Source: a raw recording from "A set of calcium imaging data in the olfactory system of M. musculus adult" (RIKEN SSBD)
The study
Two-photon GCaMP imaging in living adult mice of olfactory sensory neurons (cell bodies or axon terminals) and of mitral/tufted (M/T) cell dendrites in olfactory bulb glomeruli, under controlled nasal airflow and odor. Series vary airflow rate, odor, dilution, and periodic versus continuous airflow.

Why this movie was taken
It is one trial of a concentration series, valeraldehyde 1:300 (odor and dilution inferred from the label 'Var300'; the meaning of 'Val-Bz' in the file name is not explained). The mouse is tracheotomized, with artificial sniffing, one cycle per 0.6 s (inferred). M/T cells express GCaMP3 (brighter when calcium rises); that these are dendrites in glomeruli is inferred. Both panels show the same 509 x 24 µm strip, 0.66 µm per pixel, enlarged 3x. Top: fluorescence. Bottom: dF/F against the mean of 48-53 s, 4 µm blur: black no change, red +30%, yellow +80%, white +150% or more (clipped), blue -25%, cyan -50%. 207 frames, 0.106 s apart, each the mean of 3 scans, cover 48.0-69.8 s of a 73 s recording. Stimulus times are not recorded; onset is inferred at about 55 s. No motion or bleaching correction.

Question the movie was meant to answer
Does M/T cell calcium change around odor presentation at this dilution and, if so, where along the strip, in which direction, and with what timing relative to the sniff cycle?

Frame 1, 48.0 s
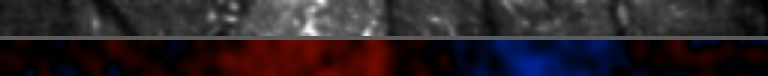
Mitral and tufted cells carry the olfactory bulb's output, and each normally sends its apical dendritic tuft into a single glomerulus. There, axons of sensory neurons sharing one odorant receptor excite the tuft with glutamate, while periglomerular and other interneurons restrain it. Excitation admits calcium through voltage-gated channels and NMDA receptors, which brightens GCaMP3; inhibition can lower calcium only if the cells were already active. Because the mouse breathes through its trachea, the artificial sniff alone sets nasal airflow, so the trial can ask which tufts valeraldehyde excites or suppresses, and whether they follow the 0.6 s cycle.

The strip probably crosses several glomeruli: textured neuropil is broken by dark gaps, likely glomerular borders or blood vessels. The tufts are probably already active before the inferred odor onset. One brightly fluorescent territory, roughly 110 µm wide, stands about 10% above its own baseline mean and stops sharply at a dark gap, while a territory beyond the next stretch of neuropil sits about 7% below its mean. Opposite deviations argue against a uniform brightness change and suggest glomerulus-specific ongoing activity, perhaps at different sniff phases, since airflow alone can entrain mitral and tufted cells in rats (PMC3027679). One frame cannot separate that from slow spontaneous fluctuation or local tissue movement.

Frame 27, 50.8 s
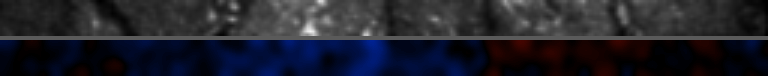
The tufts are cycling before the inferred odor onset, each territory at its own phase. The brightly fluorescent territory peaks about 10-12% above its mean at 48.5, 49.2, 49.7 and 50.3 s, one peak per 0.6 s sniff, and falls about 10% below it between peaks. The territory two gaps away runs nearly opposite with similar size, and the stretch between them rises more weakly, as at 49.4 s, when the bright one is low. Each cycle keeps one order: the bright territory peaks first, the middle one about 0.18 s later and the far one about 0.29 s later, roughly half a cycle. That rules against slow fluctuation.

Probably each airflow pulse drives sensory axons, whose sniff-locking at baseline is known from other work (PMC7378796), with input strength and local inhibition setting each glomerulus's delay. The dips are therefore more likely troughs between calcium transients than lasting suppression. Gaps and bright processes stay in place, arguing against sideways movement, though sniff-locked focal shifts remain possible. The dim neuropil next to the bright territory follows it weakly, while the outermost neuropil shows no clear rhythm.

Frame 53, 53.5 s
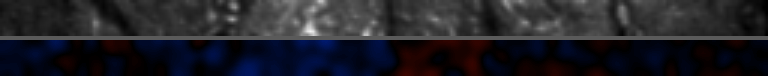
The tufts keep cycling at their own sniff phases, with no sustained rise or fall before the inferred odor onset. The middle territory peaks at 51.1-51.2 s, in an unusually large transient of about 14%, and again at 51.7 s, after dipping below its mean between. The brightly fluorescent one climbs from below its mean and peaks near 52.1 s, when the middle and far ones are low. By 53.1 s the far territory is high and the bright one deepest, and at 53.5 s the middle one has risen again. On a 0.6 s cycle this repeats the earlier order: bright, middle, far. The dimmer neuropil bordering the bright territory weakly follows its phase, perhaps through a weakly driven neighbouring glomerulus or out-of-focus signal.

Three staggered phases are hard to explain by one focal movement, which would mostly give in-phase or opposite changes. Staggered sensory input, shaped by local inhibition, is more likely, though calcium alone cannot separate the two. An odor effect must now appear as a change in this rhythm's size, mean or phase.

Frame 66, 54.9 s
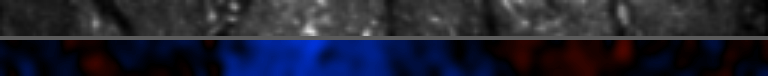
The tufts are still following the airflow rhythm, and no odor response has appeared by 54.9 s, just before the inferred onset. The brightly fluorescent territory rises at 53.9 s and again, more weakly, at 54.5 s. The middle one rises about 0.2 s after each, at 54.1 and faintly at 54.7 s, and the far one is high at 53.6 and 54.8 s, when the bright one is deepest. Repeats near 0.6 s or its double strengthen the sniff-locked reading and keep the earlier order.

The bright territory's last transient is genuinely smaller: it reaches about 3% above the mean where the earlier rhythm, at the same sniff phases, would reach 7-10%, and the following trough is slightly deeper than usual. Its mean has thus slipped by a few per cent, which could reflect spontaneous variation, mild adaptation to airflow or slight bleaching; with one trial this is no evidence of inhibition. The neuropil bordering the bright territory joins its rise clearly at 53.9 s but hardly at 54.5 s, so its coupling to the sniff is weak or variable. Two small spots beside dark gaps brighten at 54.7-54.9 s; local movement at these edges is as likely as calcium entry.

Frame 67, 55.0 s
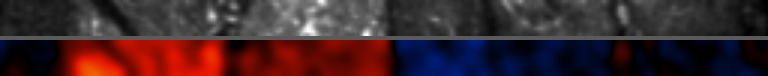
A new response begins in the dimmer neuropil bordering the brightly fluorescent territory, probably the first odor-evoked calcium entry into its M/T tufts. Across roughly 105 µm, calcium goes from near baseline to about 20-30% above it within one 0.1 s frame, far beyond this neuropil's earlier sniff-linked flicker of about 4%. A patch at the end away from the bright territory reaches nearly 50%, and a weaker strip separates it from that neighbour, which argues against out-of-focus signal and favours one or more separate glomeruli. The abruptness fits valeraldehyde arriving on an airflow pulse and driving receptor axons that release glutamate onto these tufts, close to the inferred onset.

The bright territory is probably recruited in the same frame. It jumps from 13% below its mean to 13% above, a step of 26 points where its largest earlier step was 15, and at a sniff phase where the old rhythm would still be just below the mean. The middle and far territories are slightly below their means, within their usual cycle, so this is not evidence of inhibition. Tissue texture stays in place; whether the response repeats with each sniff remains open.

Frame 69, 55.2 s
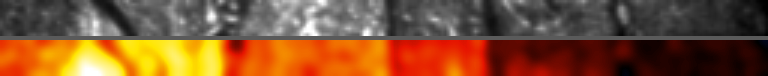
The odor response is recruiting more glomerular territories, each with its own delay and strength. In the first responding neuropil, calcium keeps climbing, from 20-30% to about 80-110% above baseline, strongest at the end away from the bright territory. The bright territory reaches nearly 50% and the middle one about 35% by 55.2 s. The middle one's steep rise comes on the early part of its usual upswing but far exceeds it, so odor input probably adds to the airflow drive. At the outer edge of the strip, dim neuropil stays near baseline at 55.1 s, then jumps to about 50% one frame later, suggesting a separate, later-driven glomerulus.

The far territory also starts to respond: it climbs from 7% below its mean to 13% above in one frame, at a sniff phase when it should be near its trough. The tufts beyond it are barely changed. Stepwise onsets with sharp borders argue against one focal shift. Receptor sensitivity, odor arrival in the epithelium or local inhibition could set the delays; GCaMP3's slow kinetics make onsets safer to compare than peaks.

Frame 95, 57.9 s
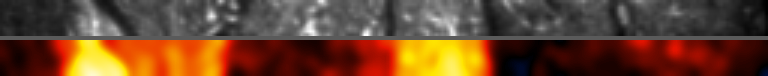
The odor response has split into brief and sustained glomerular responses, all carrying the sniff rhythm except the outermost tufts as they fade. By 55.6 s every territory is up: the outermost neuropil, late to start, reaches 150% or more, and the middle territory exceeds 80%, while the far one and the neuropil beyond it peak near 60% at 55.4-55.5 s. The outermost tufts then fall to about 15% by 57.5 s, while the adjoining end of the first responder still peaks near 100%. That sharp divide supports separate glomeruli. The tufts beyond the far territory drop to about 5% by 57.2 s, and the bright territory relaxes to about 10%.

The middle territory instead pulses between about 60 and 99% on every 0.6 s sniff, a swing more than twice its pre-odor one. It now peaks only about 0.1 s after the bright territory instead of 0.18 s, while the far one trails the bright by 0.4 s or more instead of 0.29 s. Odor thus changes sniff timing as well as level. Odor-evoked phase shifts occur in putative mitral cells in other work, attributed to inhibition (PMC7378796). Fading probably reflects receptor adaptation, reduced release or growing inhibition. The far territory's troughs stay within its pre-odor range, so suppression there is not yet shown.

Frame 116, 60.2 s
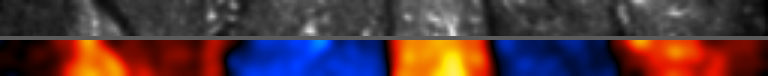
The bright and far territories now show the first convincing suppression, while other tufts stay excited. The bright territory drops from about 10% above its mean at 57.9 s to 11% below at 58.4 s, recovers only to near baseline at 58.7 s, and reaches 20% below at 60.2 s. Even its sniff peak near 59.8 s lies about 5% low, so sampling a trough cannot explain this. The far territory's sniff-averaged calcium slips below its mean from about 57.6 s and is nearly 10% low by 60 s, cycling between baseline and about 15% below.

Odor-recruited local inhibition probably lowers activity that airflow had sustained; reduced sensory input is also possible. In other work, odors excite some M/T glomeruli and suppress others in the same field (PMC11908152). The middle territory still pulses between about 55 and 100% with each sniff, 0.1 s behind the bright one, and the far one now runs half a second behind the bright. The first responder follows the bright territory's timing but weakens, its outer end remaining strongest. Beyond the far territory, tufts climb to about 35% by 58.7 s and stay near 25-40%, pulsing with the sniff: a late excitation. Opposite changes across sharp, stationary borders argue against bleaching or one focal shift.

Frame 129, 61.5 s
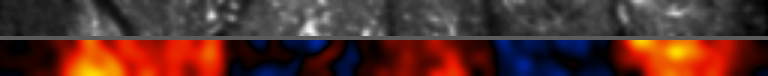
The middle territory abruptly loses most of its sustained excitation, while suppression of the bright territory seems to lift. The middle tufts still reach about 90-95% at 60.6 s, but their next sniff peak, at 61.0-61.1 s, stops near 75%. They then fall to about 45% at 61.3 s and 16% at 61.5 s. One sniff earlier, at 60.9 s, they stood near 60%, so sniff phase alone cannot explain the loss. A fall this fast suggests that excitatory drive nearly stopped, with GCaMP3 decay perhaps lagging behind.

The bright territory moves oppositely, from about 20% below its mean at 61.3 s to near baseline at 61.5 s, above its previous sniff peaks of about 10% below; similar brief rebounds make lasting release unproven. Odor ending is a plausible common cause, withdrawing excitation from one glomerulus and recruited inhibition from another. Yet the first responder's outer end, though weakened to 30-50%, and the tufts beyond the far territory, at 40-50%, remain high, and the far territory still cycles below its mean. Lingering odor or prolonged dendritic activity could sustain these, or inhibition may have selectively silenced the middle tufts.

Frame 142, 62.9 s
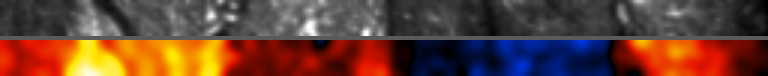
The glomeruli have entered a new pattern: the middle tufts are briefly suppressed, while the first responder, bright territory and outermost tufts regain calcium. The middle territory reaches baseline at 61.8 s, then stays about 7-16% below its mean from 62.0 to 62.7 s. That spans a full sniff, so this is more than a trough. At its next sniff peak, 62.9 s, it is only about 3% low, so the undershoot may be easing. Reduced sensory drive, local inhibition or hyperpolarization after prolonged firing could cause it.

The outermost tufts, flat since their first response faded, jump from baseline to about 20% within 0.2 s, then to 46% at 62.6 s, one sniff later. Their second excitation is therefore sniff-locked from its start, unlike their silent pre-odor state, which favours phasic synaptic input over focal drift. The first responder, low at 62.0 s, climbs to about 55-90%, higher at its outer end. The bright territory holds above its mean from 62.1 s, strengthening the case that its suppression lifted. An off-response to odor ending fits, but renewed drive or shifting inhibition under continuing odor would too. The far territory still cycles mostly low and the tufts beyond it stay 30-50% high, so there is no common reset.

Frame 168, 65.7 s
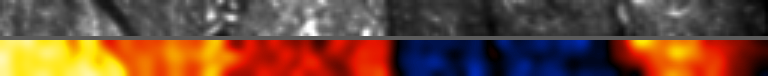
The glomeruli settle into a late state in which the airflow rhythm rides on a different mean level in each territory, with altered timing between them. At matching sniff phases (63.3, 63.9 and 65.7 s), the outermost tufts climb from about 60% to 80% and then 100%, so their second excitation is truly growing, and they swing by about 40 points each sniff. The bright territory cycles between about 7 and 26% above its mean and no longer dips below it, so its suppression has lifted. The middle tufts range from about 14% below to 5% above their mean, their undershoot easing. The far tufts cycle from baseline to about 16% below.

Airflow probably still drives them all, but their pre-odor spacing has not returned. The bright territory now leads the middle one by about 0.28 s instead of 0.18 s, and the far one by 0.47 s instead of 0.29 s. Changed sensory drive or inhibition could shift these phases. The first responder fades slightly and the tufts beyond the far territory cycle between about 25 and 50%. Lingering odor, persistent dendritic activity or relief from inhibition could sustain this late excitation; its delayed growth in the outermost tufts is hard to explain by slow GCaMP3 decay.

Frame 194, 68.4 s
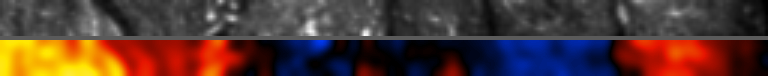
The late state is relaxing glomerulus by glomerulus, with the airflow rhythm still running underneath. At matching sniff phases, the bright territory falls from about 24% above its mean at 65.7 s to 19% at 67.5 s, and from 7% at 66.6 s to slightly below its mean at 68.4 s. The first responder weakens alongside it, from about 40% to 25% over 66.6-68.4 s. The bright territory's shallow dip below its mean fits a slow return toward its pre-odor level better than renewed suppression.

The middle tufts swing up to about 10% either side of their mean, so their undershoot has largely passed, though their average slides a few per cent low again by 68.4 s. The far tufts remain low, averaging 10-12% below their mean, slightly deeper than in the preceding seconds. The outermost tufts stop climbing and cycle between about 57 and 106%. They and the slowly fading tufts beyond the far territory probably still receive excitation with each sniff, through lingering odor or persistent network activity. The uneven decay argues against uniform bleaching.

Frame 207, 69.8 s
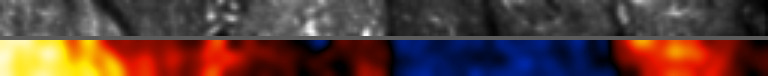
The airflow rhythm continues to the end of the movie on long-lasting, glomerulus-specific calcium offsets, but the glomeruli keep a different relative timing from before odor. The bright territory dips slightly below its mean at 68.4 and 69.6 s, but stands roughly 10% above it at 68.6, 69.2 and 69.8 s, 0.6 s apart. The middle tufts are highest during its troughs, about 0.3 s after its peaks instead of 0.18 s. The far tufts are least low on its rises, about 0.47 s after its peaks, whereas before odor they peaked in its troughs. The sequence survives, but its spacing has not returned.

The far tufts stay 6-19% below their mean, and the middle ones slip mostly below theirs again. Persistent inhibition or reduced excitation could explain both. The outermost tufts still cycle near 60-110%, while the first responder weakens further.

Around the inferred odor presentation, M/T calcium therefore changes in both directions, with distinct delays and durations and lasting shifts in relative sniff timing, without losing airflow locking. Lingering odor and persistent network activity remain unresolved.

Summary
Mitral and tufted cell tufts gather sensory input in glomeruli, where receptor axons excite them and local interneurons restrain them. From 48.0 to 54.9 s the bright, middle and far territories cycle with the artificial sniff, in that order, probably because airflow itself drives their inputs. At 55.0 s calcium jumps in the first responder and, more weakly, in the bright territory. Within 0.4 s every territory is up, with the outermost tufts starting 0.2 s late and reaching 150% or more. The responses then diverge, still pulsing with the sniff except in the outermost tufts, which fade to about 15% by 57.5 s. The middle tufts pulse between 55 and 100% until about 61.1 s, and the far and bright ones sink below their means from about 57.6 and 58.3 s. Between 61.1 and 62.9 s the middle tufts collapse and undershoot, the bright suppression lifts and the outermost tufts are re-excited, now locked to the sniff. Different offsets persist to 69.8 s, with airflow cycling underneath at altered relative phases. Odor-recruited inhibition probably shapes these differences, but calcium cannot separate it from changed sensory drive.

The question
The movie answers it partly. M/T calcium clearly changes near the inferred onset: the 54.9 s frame shows only the airflow rhythm, while 55.0-55.6 s show excitation spreading through all territories. Direction depends on place and time. At 57.9 s the first responder's outer end and the middle territory are strongly excited; at 60.2 s the bright territory is about 20% low; at 62.9 and 69.8 s the middle and far territories are low while the tufts beyond them and the outermost ones are high. Sniff locking persists throughout: the middle swing more than doubles during its excitation, and tufts with almost no rhythm before odor acquire one. Relative timing changes too. Behind the bright territory, the middle one lags 0.18 s before odor, about 0.10 s during it and 0.3 s late; the far one lags 0.29 s, then about 0.48 s in both later periods. The sniff itself is unrecorded, so absolute phases are unknown. Unrecorded stimulus times, the lack of a blank trial and only one trial leave odor causation, true latency and odor offset unproven.

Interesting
First, the territories keep one cyclic order, but their spacing changes during the response and stays changed. Odor may reset each glomerulus's delay through stronger sensory drive or inhibition; odor-evoked phase shifts are known in putative mitral cells (PMC7378796). I am confident of the relative shifts, less of their cause, since calcium decay can also reshape a transient. Recording the sniff command and imaging receptor axons would locate their origin; changing the sniff period would show whether delays are fixed in time or phase.

Second, the middle tufts lose most of their excitation at 61.1-61.5 s, then undershoot at 62.0-62.7 s, as the bright suppression lifts. Odor ending could explain both; selective inhibition could too. I am confident of the sequence, not the cause. Varying odor duration with recorded valve times and blocking GABA receptors would help.

Third, the outermost tufts respond, fade to baseline, then climb again to cycle between about 60 and 110%, swinging about 45 points with each sniff although they had no rhythm before odor. Slow GCaMP3 decay cannot explain this, and slow focal drift would not readily add such a rhythm; lingering odor or network activity might. I am fairly sure it is neural. Blank trials, longer recordings, a static structural marker and axon imaging would test it.

